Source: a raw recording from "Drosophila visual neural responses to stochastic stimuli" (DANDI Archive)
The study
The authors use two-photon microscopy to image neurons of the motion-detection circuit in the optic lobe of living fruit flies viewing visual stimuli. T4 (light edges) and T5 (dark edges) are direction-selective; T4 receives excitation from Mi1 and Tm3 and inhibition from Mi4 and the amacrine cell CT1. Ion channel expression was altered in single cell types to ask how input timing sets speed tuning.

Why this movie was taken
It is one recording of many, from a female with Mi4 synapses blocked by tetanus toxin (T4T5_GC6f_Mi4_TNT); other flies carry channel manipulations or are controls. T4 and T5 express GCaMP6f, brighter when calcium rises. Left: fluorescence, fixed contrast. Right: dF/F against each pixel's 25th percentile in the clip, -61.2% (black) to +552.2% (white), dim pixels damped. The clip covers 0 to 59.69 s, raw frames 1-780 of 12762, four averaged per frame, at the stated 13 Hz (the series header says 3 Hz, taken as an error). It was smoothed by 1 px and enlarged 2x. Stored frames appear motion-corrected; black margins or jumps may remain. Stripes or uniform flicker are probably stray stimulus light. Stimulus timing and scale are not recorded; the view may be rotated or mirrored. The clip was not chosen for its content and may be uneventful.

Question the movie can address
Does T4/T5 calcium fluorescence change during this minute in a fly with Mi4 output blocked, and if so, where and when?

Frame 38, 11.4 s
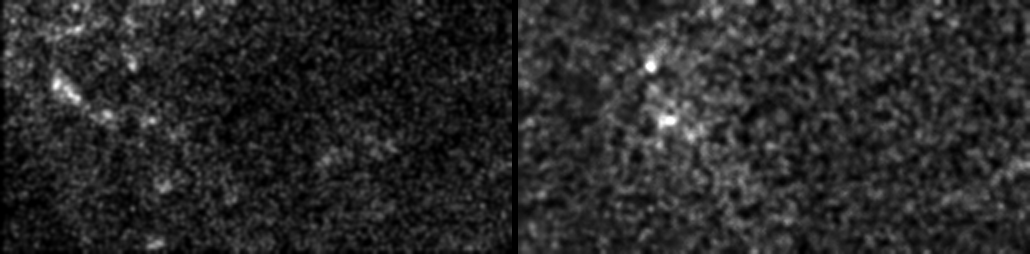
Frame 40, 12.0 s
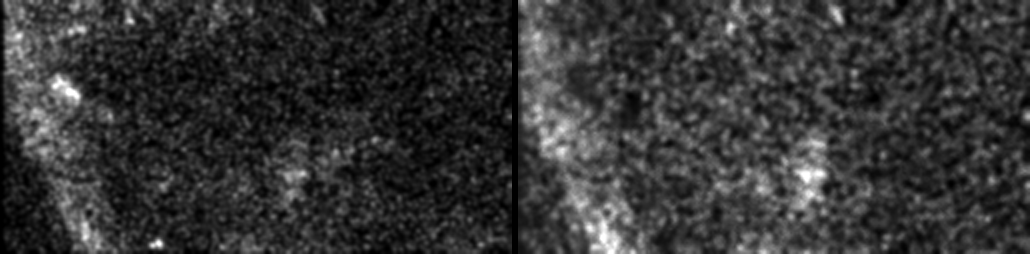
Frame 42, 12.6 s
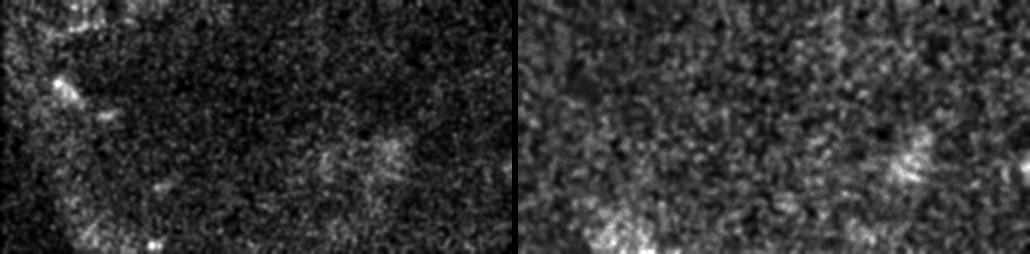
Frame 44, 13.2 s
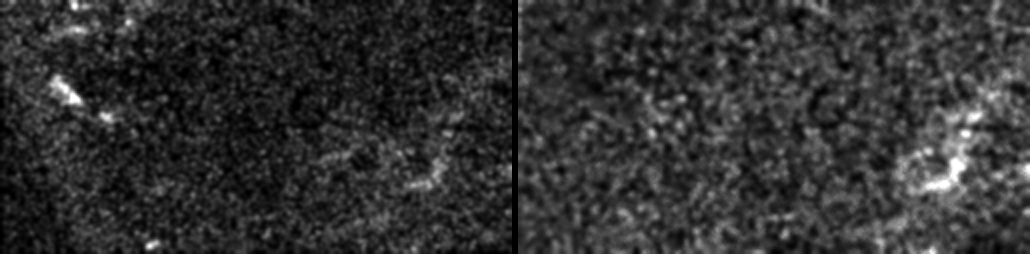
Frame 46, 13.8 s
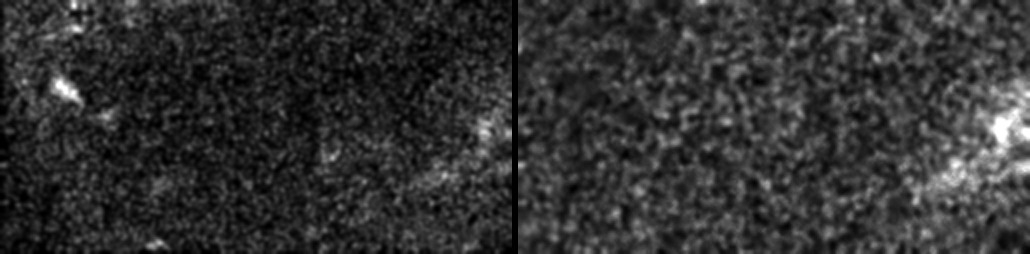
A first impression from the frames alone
Margin band responds in both directions when screen light rises, and is silent when it falls. Frames: the band is swept one way at 11.7-12.6 s and the other way at 34.5-35.7 s. It shows no rise in the waves at 23.7-26.2 and 45.5-48.6 s, when stray light falls. Known: T4 answers light edges, and its four subtypes intermingle in medulla layer 10. Inference: the band is probably T4 dendrites, the compartment that Mi4 contacts directly, so it is a good place to look for an effect of the block.

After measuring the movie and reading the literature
Fly brain band answers light edges, either direction
In one fly with an inhibitory cell type (Mi4) blocked, a curved strip of tissue lights up as a bright edge sweeps either way, with little or no response when the screen darkens, as expected if it holds the intermingled input branches of light-edge motion cells (T4).

The tests that would identify this tissue, an anatomical marker, a T4-only driver and a control fly's matching layer, cannot be run here. What follows is therefore a firm observation with an inferred identity, from one fly and one presentation per sweep.

T4 cells detect moving light edges. Their dendrites overlap in the innermost medulla, while their axons separate by direction into lobula plate layers shared with dark-edge T5 cells (established). A dendritic layer seen as a whole should answer light edges in either direction and dark edges little.

The curved band behaves this way. All 20 of 20 points along it answer both light sweeps. The pulse travels downward at 11.7-12.6 s and upward at 34.5-35.7 s, reaching 46-70 units by segment. At the times predicted from responding tissue, the dark sweeps give at most 5.6, 1.7 and 1.3 units in the three segments. Two of three stay below their quiet maximum; the top just exceeds it. Point by point, 11 of 20 show neither dark window above quiet values, 7 exceed in the first and 4 in the second, somewhat above or near chance. So the first reader's 'silent' becomes 'much weaker, none clearly resolved'. The measure does find dark responses of 24-88 units elsewhere.

Other results cut against a neat story. The band pulses in the first second without rising stray light. Its direction preference is near zero by segment but patchy by point (-0.34 to 0.42). An arc in a slowpoke-overexpressing fly that first looked like T5 dendrites answers light too, so it no longer supports the reading.

In favour, two right-hand strips answer both polarities with opposite direction preferences, like neighbouring lobula plate layers. Of five other movies, one Mi4-blocked fly clearly repeats the light-dominated pattern in a patch (113 and 76 against 8 and 16 units). One is cropped, one is weak, and two, including the only control, show no clear layer.

Image processing could not easily create the polarity difference or reversed order, but blur and averaging pool neighbouring dendrites and so could produce the two-way response from direction-selective cells. I put T4 dendrites at about 70%.

The result is ordinary: the review PMC7069908 describes the polarity and anatomy, and PMC13096777 restricted its indicator because T4 subtypes overlap. Nothing here tests the effect of the Mi4 block. The source paper could not be opened. The useful follow-up compares the same layer in control and blocked flies, with single-dendrite regions and repeated edges.

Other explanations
1. T4 axons or other mixed T4 processes: about 15%. For: also light-only with mixed directions. Against: a broad, continuous, retinotopic outer band looks like a neuropil layer.
2. Off-target GCaMP in non-directional light-responsive medulla neurons: about 8%. For: explains weak direction preference. Against: stated T4/T5 expression. Not testable here.
3. Mi4 block has made single dendrites less direction-selective: about 5% as main cause. For: genotype. Against: right-hand strips remain direction-biased, and pooling subtypes predicts the same.
4. Stray light, movement, display, averaging: under 2%. Smoothing and four-frame averaging (0.31 s) blur single dendrites and could by themselves pool directions into a two-way response; they could hide brief weak dark responses, but would not create a polarity difference or reverse travel order. The clip is an excerpt (780 of 12,762 raw frames), so later repeats are unseen.

Separate caveat: the dark edge may have missed the band's visual field. Dark activity in neighbouring tissue near the expected frames (f78-82, f156-158) argues against this.

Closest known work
Nearest: PMC7069908 (review, opened by keyword): T4 dendrites in medulla layer 10; T4 responds to light edges with little or no response to dark; four subtypes per column with directions separated in lobula plate layers (citing Maisak et al. 2013). Same polarity and anatomy; no Mi4 block.
PMC13096777 (opened by keyword): calcium imaging of T4 dendrites in medulla, with GCaMP restricted to T4b/c to avoid overlapping subtypes. Differs: solitary T4c dendrites, gratings, no Mi4 block.
PMC5582866 (opened by keyword): four T4 per column, proximal medulla dendrites; direction selectivity about 0.8 in lobula plate layers, also with light and dark edges. Differs: measured by layer, not across the dendritic sheet.
PMC5435463 (opened by keyword): EM of T4 inputs in M10; Mi4 gives 6.4%. Anatomy only.
PMC13211874 (opened by keyword): T4/T5 responses with C2/C3 blocked, not Mi4.
Left as new: at most a single-fly illustration of the known polarity in Mi4-blocked tissue.

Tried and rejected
Stray light and movement, rejected by tissue-free background, travel order and neurite tracking. A 20-point test narrowed 'silent'. The Mi1-Slo arc as a T5 counterpart, dropped after its region proved light-responsive. Third Mi4-TNT fly: light peaks 629 and 785 over 260, a possible dark response of 357, second dark sweep mostly cropped; not counted. Pixel classification: 2,726 light-only-both-ways pixels here and 0 in the null windows, but null counts of 179 in Mi1-Slo and 21 in Tm3-SloRNAi make it unreliable elsewhere. The Tm3-SloRNAi region is only weakly above quiet and was not counted.

